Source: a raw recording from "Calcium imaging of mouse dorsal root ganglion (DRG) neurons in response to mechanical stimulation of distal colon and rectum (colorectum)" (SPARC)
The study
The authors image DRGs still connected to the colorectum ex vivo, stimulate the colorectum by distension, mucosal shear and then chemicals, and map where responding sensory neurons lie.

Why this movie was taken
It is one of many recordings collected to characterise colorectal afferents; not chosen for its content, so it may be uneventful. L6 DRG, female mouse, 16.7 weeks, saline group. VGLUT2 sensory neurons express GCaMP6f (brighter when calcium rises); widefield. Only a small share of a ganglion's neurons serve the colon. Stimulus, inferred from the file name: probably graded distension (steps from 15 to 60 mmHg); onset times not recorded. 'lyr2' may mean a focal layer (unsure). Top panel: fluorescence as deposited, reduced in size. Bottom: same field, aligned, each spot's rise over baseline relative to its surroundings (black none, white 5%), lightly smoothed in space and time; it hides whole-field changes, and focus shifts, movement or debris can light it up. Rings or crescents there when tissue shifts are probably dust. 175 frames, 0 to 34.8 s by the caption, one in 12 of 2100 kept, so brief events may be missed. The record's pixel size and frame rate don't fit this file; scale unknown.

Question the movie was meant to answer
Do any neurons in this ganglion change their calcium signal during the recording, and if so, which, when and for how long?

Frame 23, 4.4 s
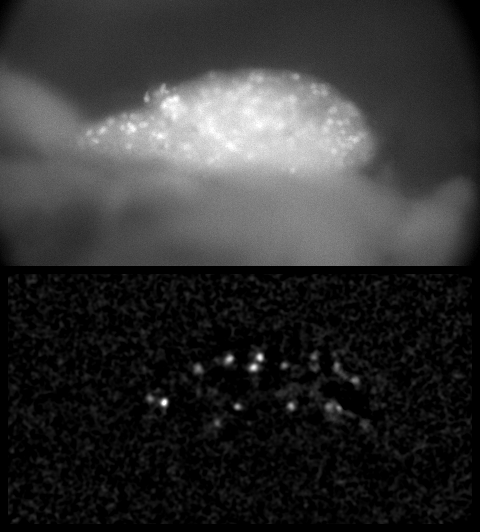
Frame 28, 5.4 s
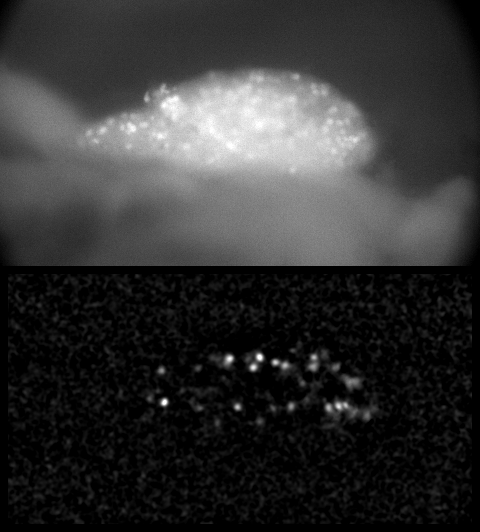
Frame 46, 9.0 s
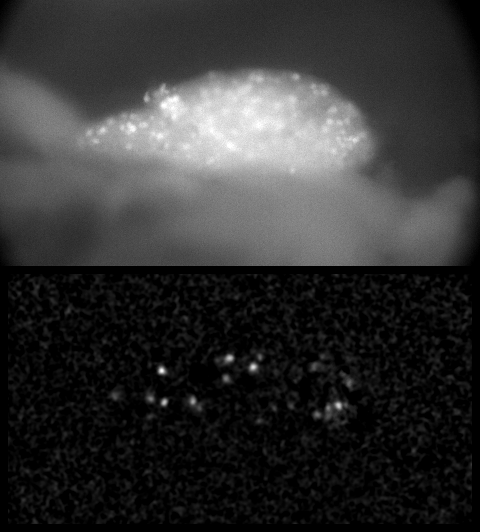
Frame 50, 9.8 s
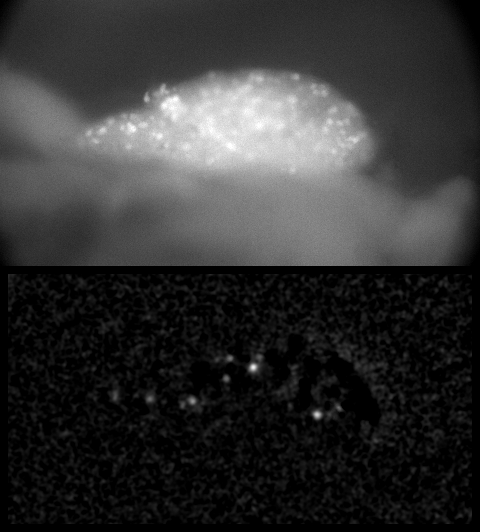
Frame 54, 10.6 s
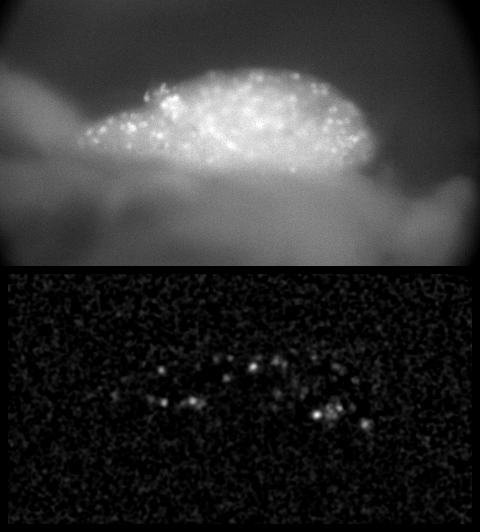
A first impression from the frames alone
Half a ganglion brightens with every pull, although few of its neurons should serve the colon. Seen: the rounded half rises about 4-5% (from the notes) and many compact somata light within it at about 4.2, 10.5, 17.0 and 23.4 s, then fade after each release. The tapered half moves as far with only a few responders. The background says only a small share of L6 neurons are colonic, so so broad a regional response is unexpected. Inference: (a) colonic afferents are grouped at this end; (b) the pull excites other axons, or the somata themselves, by traction; (c) excitation spreads among neighbours; (d) part is a tilt or refocus. The lag behind movement and the lack of growth with pull size argue against (d) alone, but an all-or-none traction response is not excluded.

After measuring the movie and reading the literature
Probable gut-stretch neurons light one ganglion end
During each of four pulls, probably stretches of the colon, 38 spots in one mouse ganglion raised their calcium signal, 20 of them crowded into the rounded end that brightens as a whole, and that number of cells is ordinary for colon sensory neurons; what excites them was not tested.

What could not be tested comes first: there is no nerve block, no passive movement of the ganglion, no tracer and no second L6 ganglion, so the cause stays inferred.

Four step-like pulls of about 5 s move the whole ganglion, matching the laboratory's distension series of 15, 30, 45 and 60 mmHg, though onsets are not recorded. In 4 of 4 pulls the round end brightens by 5-6%, while the taper changes by +0.1 to -1.1% and surrounding tissue darkens. The observation is right.

It is not optics alone. In 16 of 16 pulls over four distension movies the round end follows the movement by 0.09-0.30 s and outlasts release by 0.28-0.75 s, while the tissue below changes almost with the movement in 15 of 16 edges. Within-plateau decline supports this only in some pulls; it is absent in lyr1.

Within the glow are discrete cells: 38 sites, 20 in the round 22.5% of the ganglion, against 2-5 expected from noise or a small shift. Of 27 that clearly fall between pulls, 16 are round. They are mixed: 22 are near full size at pull 1 and 11 are graded, and in lyr1 the region grows with the pull, so the reader's lack of growth is not general.

Sites recur above a jitter control in 3 of 3 other distension movies and in the shear movie. Their crowding recurs in direction in 3 of 3, but weakly: 5/10, 9/19, 6/13, and several stricter thresholds are not significant. Regional brightness, which does not rely on counting cells, is the firmer evidence that one end dominates.

The reader's surprise does not survive the literature. The laboratory estimates that 3.3% of VGLUT2 neurons serve the colorectum and records 20-80 per ganglion. Thirty-eight is ordinary. Widefield projection of defocused responders probably makes half the ganglion seem to glow; haze away from cells follows them (r=0.92), but it was not deconvolved.

What is left is crowding at one end. Guo 2019 (PMC6513768, opened) reports caudal clustering only for high-threshold muscular afferents and calls other classes widespread. Here 11 of 22 sustained sites are at the round end too, in one ganglion of one mouse with unknown orientation. All-or-none traction on the nerve remains possible (about 15%). Most likely (about 75%) this is ordinary colorectal afferent activation, unevenly placed in this ganglion.

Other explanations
(b) Traction excites axons or somata, all-or-none. Not excluded; no nerve block or passive-movement control. For: movement accompanies every rise; in the shear movie the rise also starts with a 0.23-0.35 px shift and fades as position drifts back. Against: the taper moves as much with 2 of 27 stimulus-locked peaks; 0.14-0.36 px already gives about 50-100% of the largest pull's effect; cells adapt, drop out or grow individually. About 15%.
(c) Spread among neighbours. For: responders are neighbours. Against: no front seen at 0.2 s sampling, but only one frame in 12 is kept, so it is untested. About 5%.
(d) Tilt, refocus or illumination alone. Against: lag in 16 of 16 pulls, while tissue below changes with the movement, opposite sign in that tissue, repeatable sites. A position-locked darkening up to about -3% does exist and mixes into every trace. About 3%.
(e) Visibility bias in the hazier mid ganglion. Partly true: with an absolute threshold the crowding holds in main (14/24, p=0.0002 at 3 grey levels; 8/17, p=0.02 at 5) but is not significant at 3 grey levels in the others (4/9, 6/16, 5/12). The regional absolute change still differs (7.9 grey levels round; 3.0, 0.0, -0.8 elsewhere).

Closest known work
PMC6513768 (Guo 2019, opened) is the nearest: same laboratory, mouse line, ex vivo L6 preparation and protocol; 791 colorectal afferents from 14 mice, 90.8% in L6, 20-80 per ganglion. Same: many L6 neurons respond to graded distension and shear, and one class (high-threshold muscular) clusters caudally. Differs: other classes are called widespread in data pooled over mice; here, in one ganglion of unknown orientation, sites near full size at pull 1 are also crowded at one end (11 of 22 in 22.5% of area). It also cites tracing (La 2011, 2016) as showing sparse spread without clusters. What is left as new is only this single-ganglion clustering and the diffuse glow.
PMC7991386 (opened): same method, no within-ganglion map.
PMC4569744 (title and abstract opening only): mechanical stress activates myenteric neurons; precedent for rival (b) in other cells.
PMC7313462 (title and abstract opening only): Piezo1 in DRG neurons; background for (b).

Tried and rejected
- Counting responders among bright resting cells found almost none (round end 1 of 36 in at least three steps); replaced by response-map peaks with noise and shift nulls.
- Local negative peaks are about as frequent as positive ones (25 negative against 20 positive in the round end), because contrast is relative to surroundings; single weak peaks should not be trusted.
- At 1.5% the shift null gives 14 (lyr1) and 7 (lyr3) false peaks against 36 and 19.
- Stricter clustering checks weaken the repeats: lyr1 not significant at 3%, 3 grey or 5 grey levels; lyr0 not at 3% or 3 grey; lyr3 not at 3 grey, nor against resting cells at 1.5% and 3%.
- Adaptation on a flat plateau does not generalise.
- In lyr1 motion adds to the fit (R2 0.857 to 0.935).
- A check failed to run; rerun as 31.
- Could averaging or excerpting create it? Traces are from the deposited view, reduced in size, not the relative-contrast panel. Keeping 1 frame in 12 cannot create plateaus of 5 s, but limits lag to about one frame at onset and hides fast spread. Widefield projection can and probably does create the 'whole half' look from defocused cells. The round-end window was chosen after the first reader saw main, so main's p values are optimistic; the repeats are the fairer test.

